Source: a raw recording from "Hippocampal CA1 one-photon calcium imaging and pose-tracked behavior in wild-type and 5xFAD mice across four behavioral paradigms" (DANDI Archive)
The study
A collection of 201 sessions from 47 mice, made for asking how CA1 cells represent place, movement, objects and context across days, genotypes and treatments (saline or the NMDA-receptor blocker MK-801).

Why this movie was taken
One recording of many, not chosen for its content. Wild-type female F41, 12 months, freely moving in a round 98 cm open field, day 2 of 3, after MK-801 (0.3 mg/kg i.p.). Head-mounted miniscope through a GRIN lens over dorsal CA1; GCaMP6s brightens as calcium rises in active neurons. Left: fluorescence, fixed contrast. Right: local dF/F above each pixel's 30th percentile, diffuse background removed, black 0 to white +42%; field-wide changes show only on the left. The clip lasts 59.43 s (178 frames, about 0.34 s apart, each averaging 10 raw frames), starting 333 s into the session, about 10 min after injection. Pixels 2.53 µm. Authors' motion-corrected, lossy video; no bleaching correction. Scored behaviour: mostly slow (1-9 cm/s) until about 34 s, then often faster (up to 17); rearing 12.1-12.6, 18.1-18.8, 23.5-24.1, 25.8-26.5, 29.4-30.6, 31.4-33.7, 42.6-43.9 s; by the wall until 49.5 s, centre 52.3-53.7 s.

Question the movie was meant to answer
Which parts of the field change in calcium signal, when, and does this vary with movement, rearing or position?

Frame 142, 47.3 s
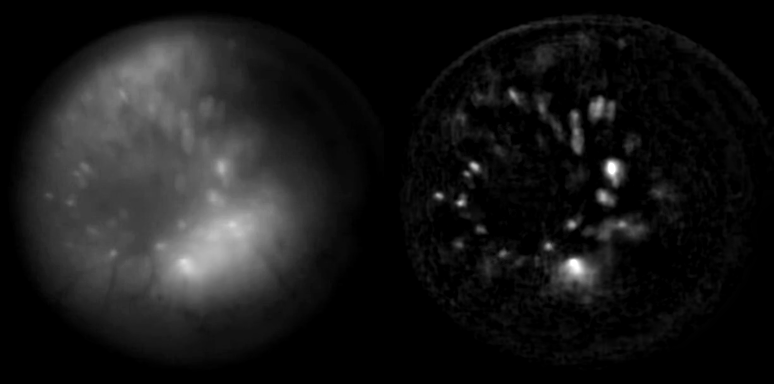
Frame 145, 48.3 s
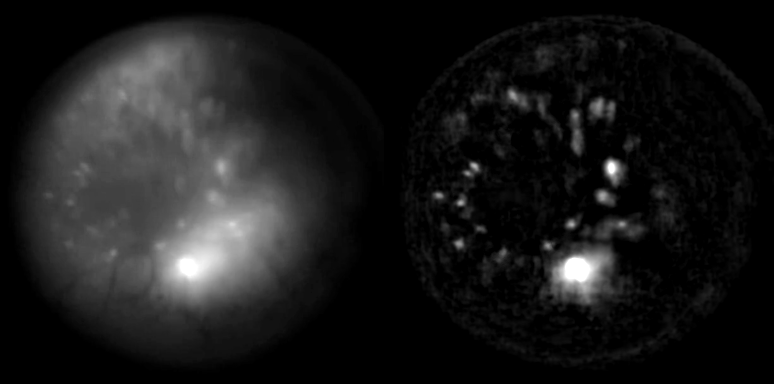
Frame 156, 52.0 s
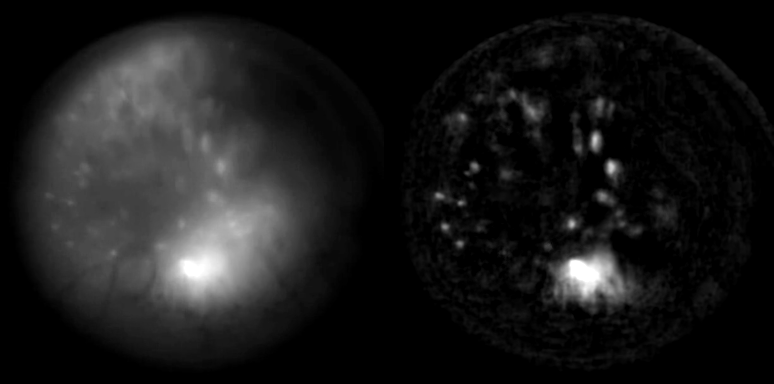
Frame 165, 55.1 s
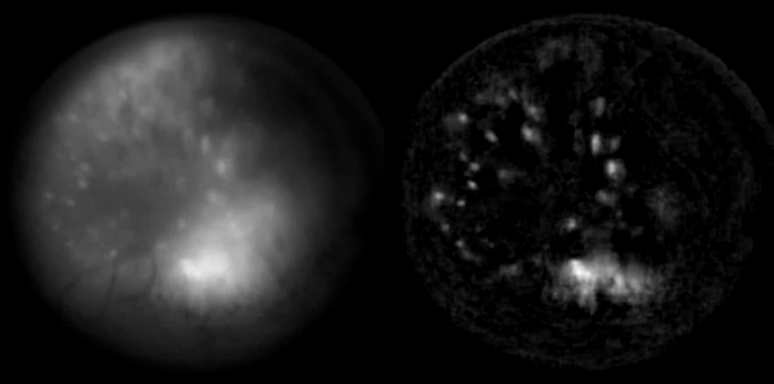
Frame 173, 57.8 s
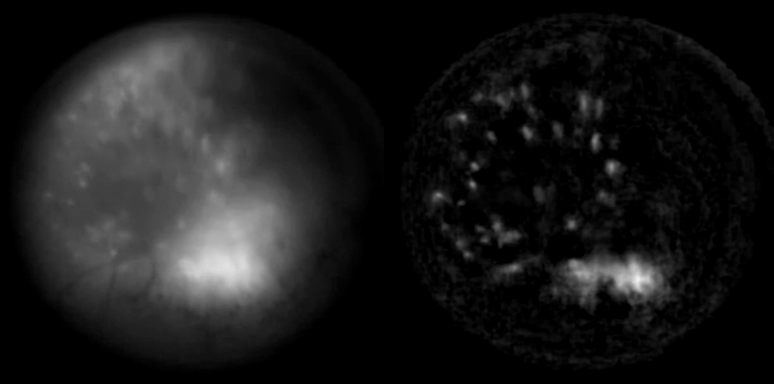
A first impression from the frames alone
Slow calcium front with the core emptying while the flank fills. Seen: the core saturates, then fades while the adjoining flank rises to the display ceiling; the outer edge advances over several seconds at about 10-20 µm/s (earlier notes) and then stalls. Established: scatter from a fixed source should fade with it, and CA1 microwaves with viral GCaMP are reported at 5-25 µm/s. Inference: a local wave, perhaps favoured by dense expression, fits best. Neighbours firing in sequence as the mouse moved, or glial calcium under the CAG promoter, remain possible. If it is a wave, cells extracted from this region could be mistaken for place-coding neurons.

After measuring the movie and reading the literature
Slow calcium wave creeps through mouse hippocampus
In one mouse, one patch of very bright calcium signal crept sideways through the hippocampus for about ten seconds, fading behind and brightening ahead, much like slow abnormal waves already reported after heavy viral delivery of the calcium sensor.

What could not be tested comes first. Cell type, cause and raw-rate onsets are out of reach, no saline clip exists, and everything below rests on one mouse. Of three large bright events in F41, one travels, one spreads outward and one stands still; the four other mice show no sustained equivalent in a minute each.

The travelling event is real. From about 47 s the core of the brightest area rises by over 70% and clips the display. Over the next ten seconds it falls to +20% while tissue 120-150 µm away climbs from about +15% to +102%, and the summed signal stays roughly constant. The centroid moves 125 µm at about 13 µm/s, and leading and trailing edges both advance. Motion is under 0.7 px and other tissue is steady.

The stated refutation was two stationary sources trading brightness. Two-source synthetics leave 0.03%, the data 0.92%, and a middle component peaks in between. But this test is not specific. The standing event at 8-17 s and the day 3 event also exceed their two-source synthetics, and three fixed sources lit in order come close. Local onsets run in sequence from 47 to 57 s yet jump near 560-590 µm. In the late, unclipped frames two components suffice. One-photon blur could smooth a few groups into a front. I call it an ordered, uneven advance.

It resembles the Ca2+ microwaves of PMC11265795: 200-300 µm, 5-25 µm/s, plateau-like, after high-titre viral expression. Titre here is similar; promoter and imaging differ. That expression causes it is inferred from likeness alone.

Behaviour speaks both ways. Ignition falls in a running bout, but before the mouse leaves the wall; the 8-17 s event came at 1-2 cm/s. The day 3 event, without drug, occurred at 2-6 cm/s in the same region and spread outward from 30.2 to 36.3 s. So a large event does not need MK-801 in this mouse, while the only one-way travel occurred under drug. The 8-17 s event rose together across 75 µm, so not every bright event here is a wave.

Glial calcium and ordered recruitment of a few groups remain open. The record mentions no waves and no source paper was found. The practical point, that cells extracted from such a patch could pass as place- or speed-tuned, is untested here, and the earlier paper already raises interference with place-cell activity. What is left as new is one candidate case with a CAG-driven sensor under one-photon imaging in a freely moving mouse.

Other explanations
1. A few fixed cell groups recruited in order, by place, speed or otherwise, about 15%. For: ignition at 46-48 s falls in a 17 cm/s bin; the mouse leaves the wall at 49.5 s; onsets jump; three-source synthetics come close. Against a behavioural driver: onset near 47 s precedes leaving the wall; the 8-17 s event came at 1-2 cm/s and the day 3 event at 2-6 cm/s, both by the wall. Three events cannot exclude it. Without external drive, ordered recruitment is itself hard to separate from a wave.
2. Glial calcium wave, about 10%. For: CAG is not neuron-restricted; seconds-long plateau. Against: core rise from 6% to 65% in about 1.3 s and likeness to the published events. Not excluded.
3. Exactly two stationary sources plus scatter, about 3%: a middle component peaks near 52.5 s, but see the limits of this test above.
4. Motion, focus or display artefact, below 1%.
5. Seizure or spreading depolarisation, about 1%: stays confined.
MK-801 is not necessary for large events (1 of the 3 was drug-free), but the only one-way travel was under drug, so its effect on travel is untested.

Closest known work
Nearest: PMC11265795 (eLife 2024, opened): Ca2+ microwaves in CA1/CA3 after AAV-syn GCaMP or RCaMP, 200-300 µm, 5-25 µm/s, plateau-like, titre- and time-dependent. Same: region, size, speed, shape, titre. Differs: two-photon and synapsin promoter there; here one-photon, freely moving, CAG promoter, 12-month mouse, MK-801. It already says other constructs or promoters may do this and that place-cell activity may be obscured. Left as new: one candidate case in the CAG, one-photon, freely moving setting.
PMC8775446 (passages opened): miniscope CA1 place cells with the same AAV-DJ-CAG-GCaMP6s; word search returned no calcium waves.
PMC11592077 (passages opened): MK-801, open field, CA1 miniscope, AAV-syn-jGCaMP7s; no waves in the passages returned.
PMC12405281 (passages opened): 5xFAD CA1 miniscope, AAV5-Syn-GCaMP6f; no calcium microwaves in the passages returned.
PMC5784157 (abstract opening only): slow NMDA-insensitive moving source in epileptic hippocampus in vitro.

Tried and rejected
Display clipping as the cause (f144-161 only); motion; focus or field-wide change; one fixed source (rank 1 leaves 11%). Two fixed sources: disfavoured, but the test is weaker than it first looked, because real data never reach the synthetic noise floor and the standing event fails it too. Raw edge speed is not proof: two-source synthetics also grade raw half-rise times, 48.0 to 53.7 s.
Projection and averaging: one-photon light sums over depth, so blur can turn discrete groups into a smooth front, and depth or cell type is lost. Averaging 10 frames (0.34 s, about 4 µm of travel) cannot create a 10 s shift. Lossy compression acts on far smaller steps than +100%. The finding is read from the left panel, so baseline choice on the right does not matter. The 59 s excerpt cuts off the end of the event and hides event rate.
Failed runs: a check (partly; rerun as 17), a check (no output; rerun as 35-37), a check (partly; rerun as 38). Searches on astrocyte waves and spreading depolarisation gave no closer match. Positive control: the broad-patch detector found the visible 8-17 s event.

